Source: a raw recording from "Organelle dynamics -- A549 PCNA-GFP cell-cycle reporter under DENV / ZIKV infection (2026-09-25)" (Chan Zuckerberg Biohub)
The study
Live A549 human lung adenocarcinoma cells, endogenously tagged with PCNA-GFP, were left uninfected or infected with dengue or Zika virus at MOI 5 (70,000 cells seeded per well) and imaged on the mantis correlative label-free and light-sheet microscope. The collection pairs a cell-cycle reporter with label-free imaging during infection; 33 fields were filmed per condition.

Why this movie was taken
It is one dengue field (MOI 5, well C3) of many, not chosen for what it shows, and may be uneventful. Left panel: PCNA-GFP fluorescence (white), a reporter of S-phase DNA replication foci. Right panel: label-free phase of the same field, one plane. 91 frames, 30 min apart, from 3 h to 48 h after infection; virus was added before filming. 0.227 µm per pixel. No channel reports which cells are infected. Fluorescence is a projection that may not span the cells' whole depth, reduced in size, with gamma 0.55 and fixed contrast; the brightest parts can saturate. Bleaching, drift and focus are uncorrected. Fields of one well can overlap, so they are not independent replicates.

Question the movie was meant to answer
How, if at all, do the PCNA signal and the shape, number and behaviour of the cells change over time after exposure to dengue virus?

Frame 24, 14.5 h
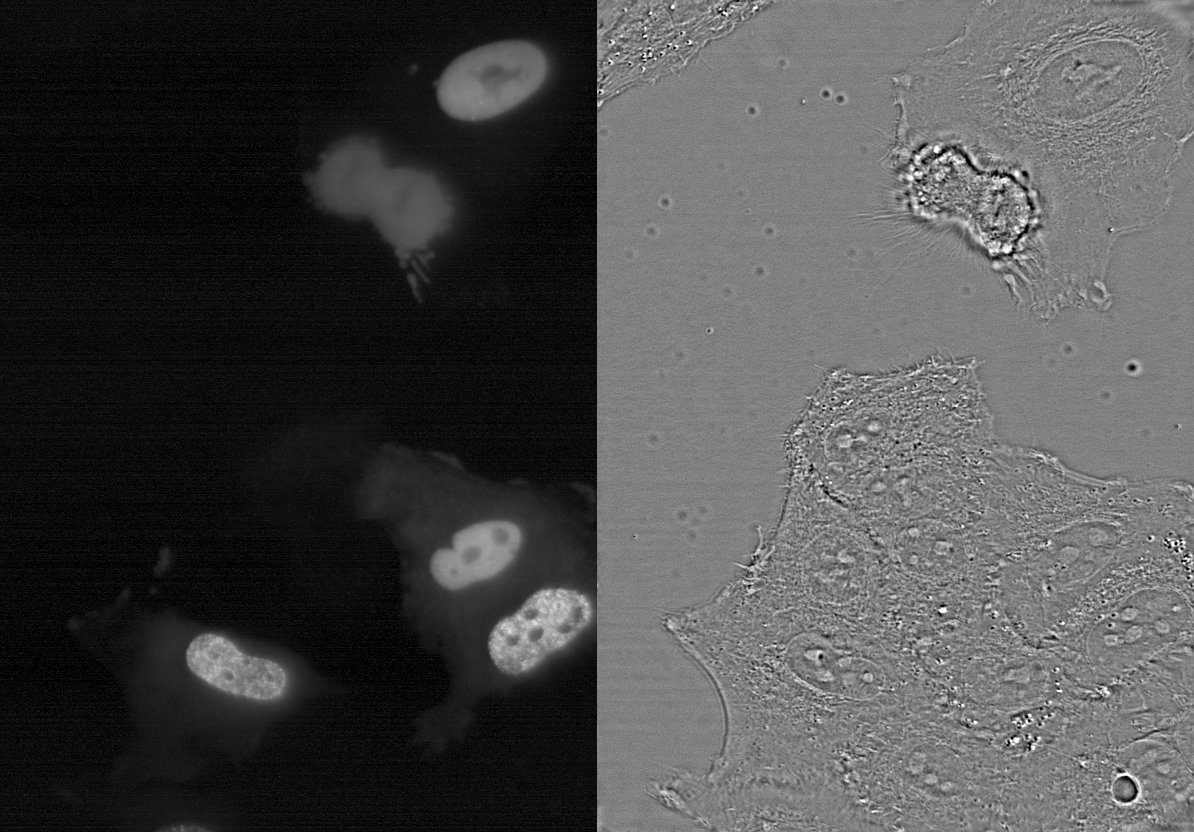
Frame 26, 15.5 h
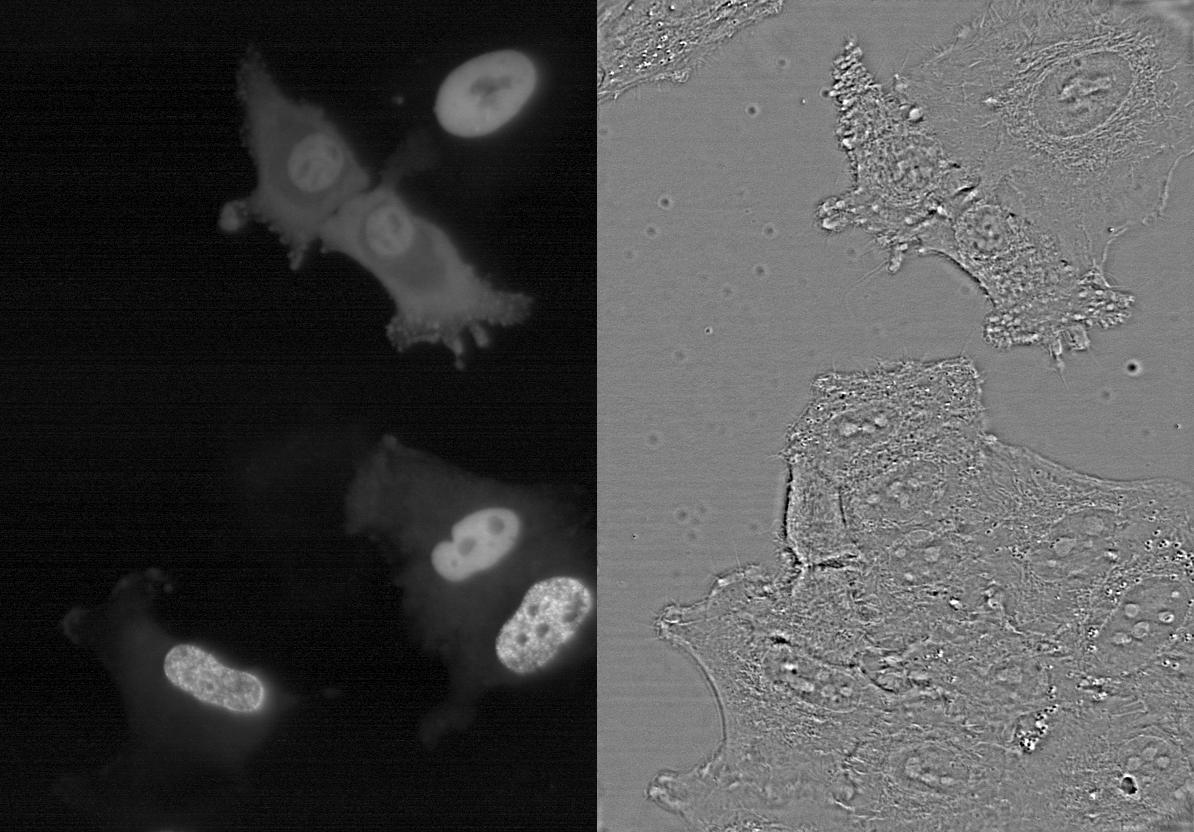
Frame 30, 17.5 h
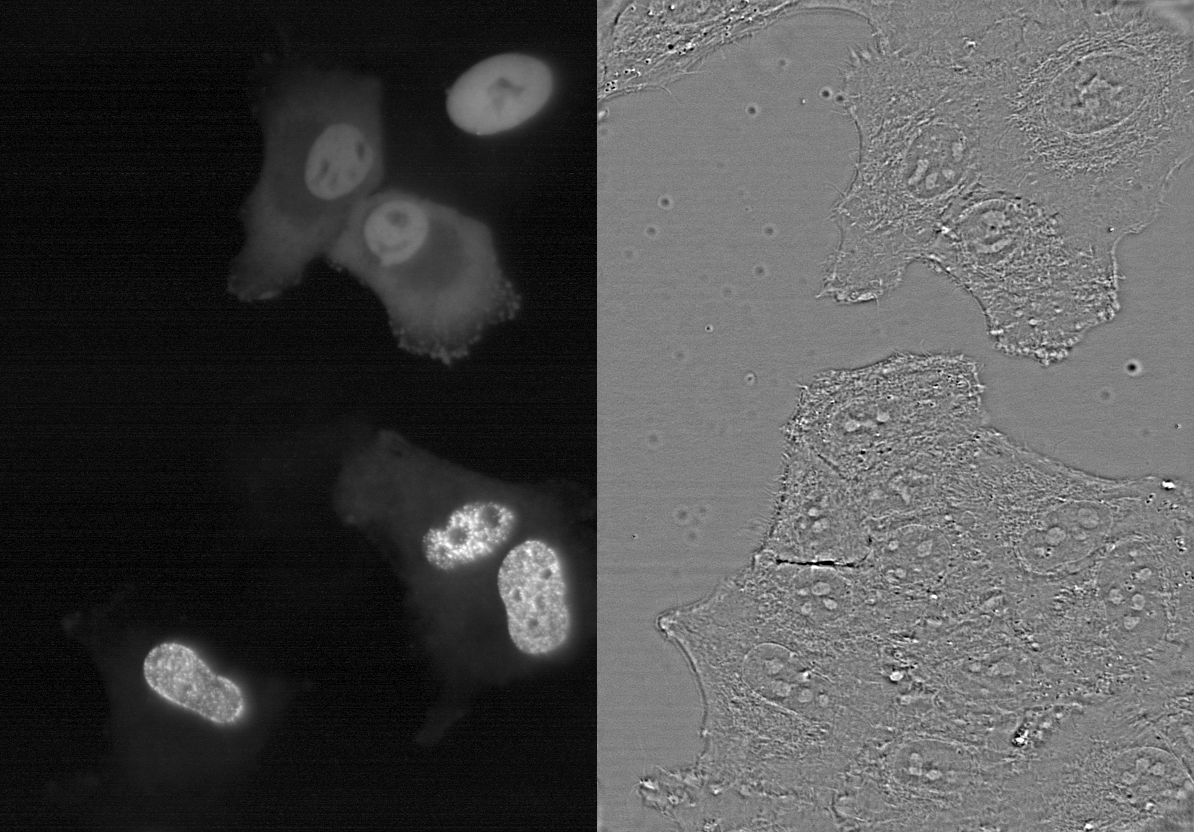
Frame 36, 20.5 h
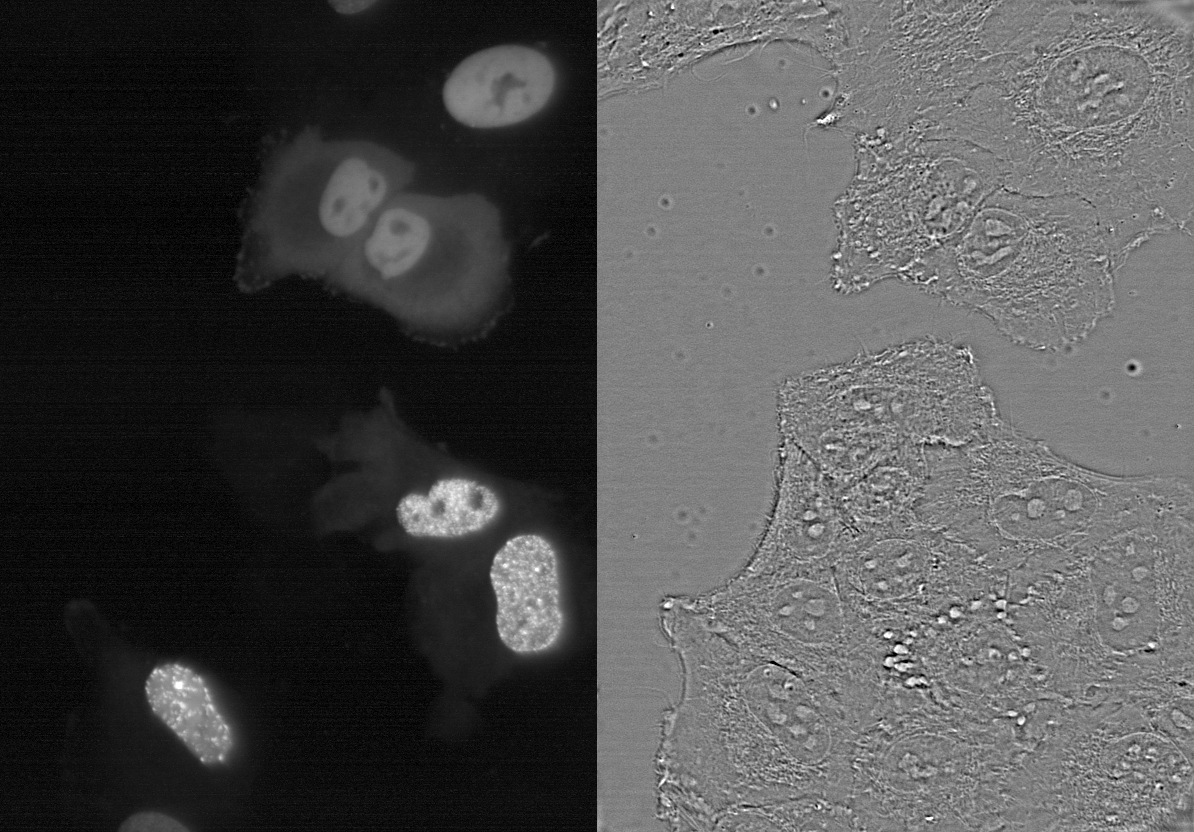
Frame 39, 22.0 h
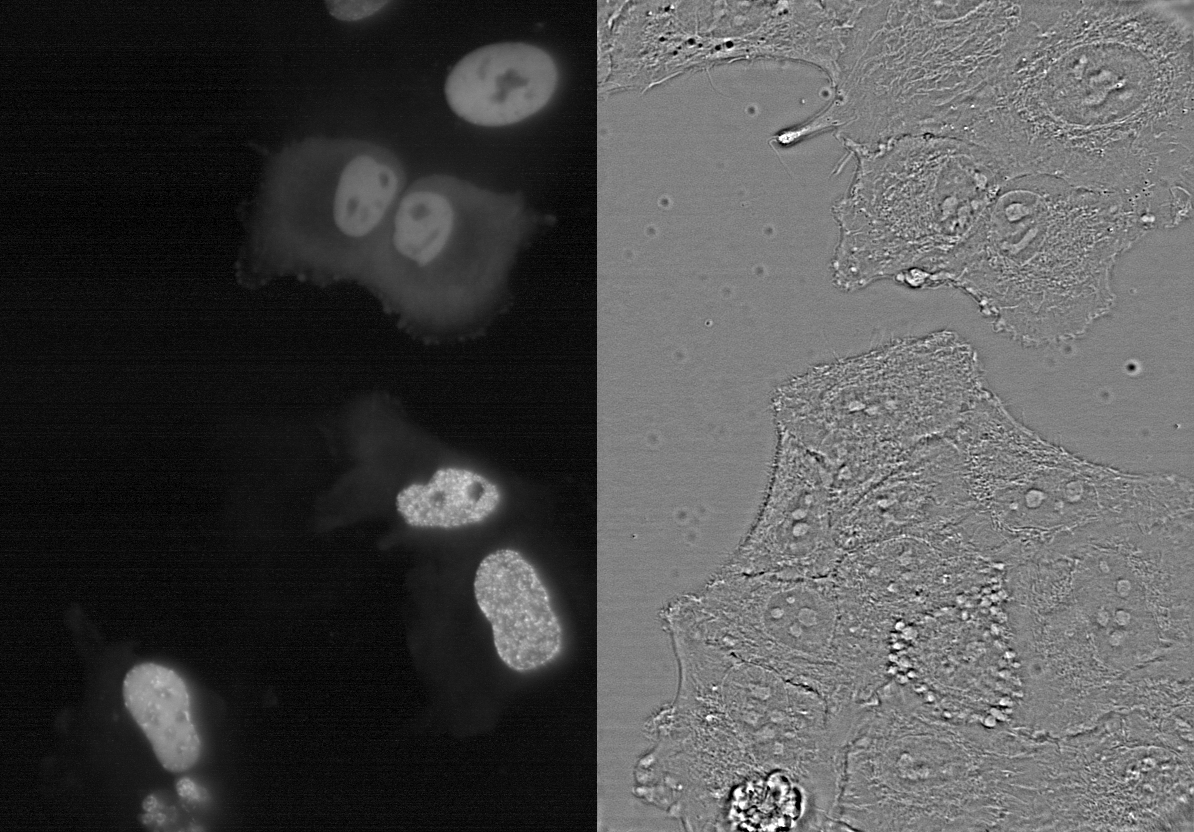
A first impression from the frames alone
Long smooth-PCNA state after S phase ends in death without mitosis. Seen: the upper neighbour keeps smooth nuclear PCNA for about 9.5 h and the right-edge cell for about 8-8.5 h. Both then collapse with PCNA condensed or fragmented rather than dispersed through the cell. The upper cell in the same field went from S exit to envelope breakdown in about 4-5 h. Inference: mitotic entry may be delayed or blocked in cells that later die, through a checkpoint or loss of the protein synthesis needed to build mitotic cyclins. Only two cells show it, and infection is unmarked.

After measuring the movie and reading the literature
Dengue-exposed cells stall after DNA-copying spots vanish
In one dengue-exposed well, 6 of 13 cells that lost the glowing spots marking DNA copying then sat for 9 hours or more without dividing, and five of those six died, whereas none of 18 uninfected cells followed to an outcome did so and 17 of them divided within 1.5 to 3.5 hours; whether the virus causes it, and whether those cells had finished copying their DNA, was not tested.

What is missing comes first: no infection stain, DNA content, EdU or cyclin data exist here, each condition is one well, and scoring was not blind. Cause and mechanism are therefore untested.

Uninfected A549 cells leave S phase in a stereotyped way: PCNA foci turn coarse and bright, vanish, and the cell divides 1.5-3.5 h later. I measured this with a focus index in three mock fields. Of 20 S exits, 17 led to mitosis in that window, two were cut off by the end of filming and one cell died at 5 h.

The two cells the first reader named break this rule, as described. The upper neighbour shows coarse late-S foci at frame 21, is smooth at frame 22, stays so for 10 h, and is a blebbing corpse at frame 42 with no mitosis seen. The right-edge cell is smooth from about frame 49-51 and condensed at frame 67, about 9 h. The comparison cell divided after 5 h, slower than any mock mitosis.

Across three fields of the dengue well, 13 S exits gave four mitoses, eight deaths without mitosis and one cell undivided at 22 h. Six of 13 stayed undivided for 9 h or more, against none of 18 mock cells with a known outcome. Against a uniform block: two dengue-well cells divided at a normal 2 h, and three deaths came within 4 h, too early to show delay.

'Smooth' was taken to mean S phase was over. That is sound for the upper neighbour. The edge cell never shows the coarse late pattern; its fine foci fade, as in five other dengue exits and two mock exits, one of those a tracking merger. Such cells may have abandoned S phase. Yet their nuclei had grown, and the edge cell kept foci for 16 h against 12-15 h in mock, so a slow but completed S is about as likely.

The downscaled, gamma-adjusted projection could flatten fine foci and so explain part of the fading. It cannot explain cells failing to divide, and a neighbour in the same frame stays speckled while the edge cell is smooth.

Dengue represses host protein synthesis in A549 and Huh7 through 36 h (PMC5225315), a plausible cause since mitotic cyclins must be made. That report finds no eIF2alpha phosphorylation, so the proposed stain is a poor test. Zika in neural progenitors shows the opposite error, unscheduled mitosis (PMC9093132). Virus-linked cell-cycle block is a known kind; what I did not find in print is this live PCNA time course in dengue-exposed cells.

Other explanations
1. Death intercepts cells in normal G2. For: three of eight deaths at 2.5-4 h; main-movie daughters that never entered S also die. Against: five deaths at 9 h or later and one cell alive at 22 h, all beyond the mock range. 0.1 as the full account.
2. Checkpoint arrest from replication stress or damage. For: fading or lingering foci, long S in the edge cell. Against: no marker here; the nearest flavivirus study, in another cell type, found checkpoints not activated. 0.25; can coexist with translation loss.
3. Pre-existing abnormal cells or light damage. For: several affected cells have bilobed or lobed nuclei, and one lobed mock cell faded and died at 5 h. Against: same light in mock, where 17 of 18 with an outcome divided. 0.1.
4. Well effect unrelated to virus (density, medium, plating). Not excluded: one well per condition. 0.15.
5. Projection, focus, bleaching or tracking artefact. Downscaling, gamma and a projection that may miss depth can flatten fine foci and lower FI, and could contribute to the fading class. Against as full cause: nucleoli remain sharp, nuclear signal stays steady, neighbours in the same frame keep foci, and absence of mitosis and death are seen without FI. Below 0.05 for the long undivided interval; about 0.15 for part of the fading.

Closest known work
Nearest opened: PMC5225315 (passages read). DENV and ZIKV repress host translation in Huh7 and A549, progressively over 18-36 h, without eIF2alpha phosphorylation. Same virus and cell type, a plausible cause; the passages returned contain no cell-cycle or PCNA result. Left as new: the single-cell time course from loss of PCNA foci to mitosis or death.
PMC9093132 (passages read): Zika in neural progenitors gives DNA damage, silent checkpoints and unscheduled mitosis. Same family and theme, opposite direction.
PMC5133962 (abstract only): Zika, cell-cycle arrest, p53 and apoptosis in neural progenitors; similar outcome, other virus and cell.
PMC5464964, PMC3447815 (abstracts only): live PCNA as a cell-cycle reporter; same readout, no infection.
PMC6219034, PMC9235186 (abstracts only): G2/M or S arrest by other RNA viruses.
No paper returned followed dengue-infected cells with live PCNA; the search covers open PubMed Central titles and abstracts only.

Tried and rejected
First segmentation run returned nothing and was replaced. An automatic signal drop could not tell mitosis from death and missed events, so fates were set by viewing. Mock counter-examples were sought; one found (0347 cell 4). Longer S as the main effect rejected: only the edge cell (16 h) exceeded the complete mock range of 12-15 h; two other dengue cells took 11.5-12.5 h. Measurements against the reading: 2 of 4 dengue mitoses had normal 2 h intervals; 3 of 8 deaths fell inside or near the mock interval; 0027 cell 3 had low FI (0.17, merged track) yet divided; nuclei of fading cells had grown. Uncertain exit frames, by hours: 0002 cell 9 (foci dimmed, partly returned), 0267 cell 6 (merged). Field 0002 also holds cells with mesh-like cytoplasmic fluorescence that later becomes nuclear; they do not look like PCNA and were excluded. No calls remained for further tests.

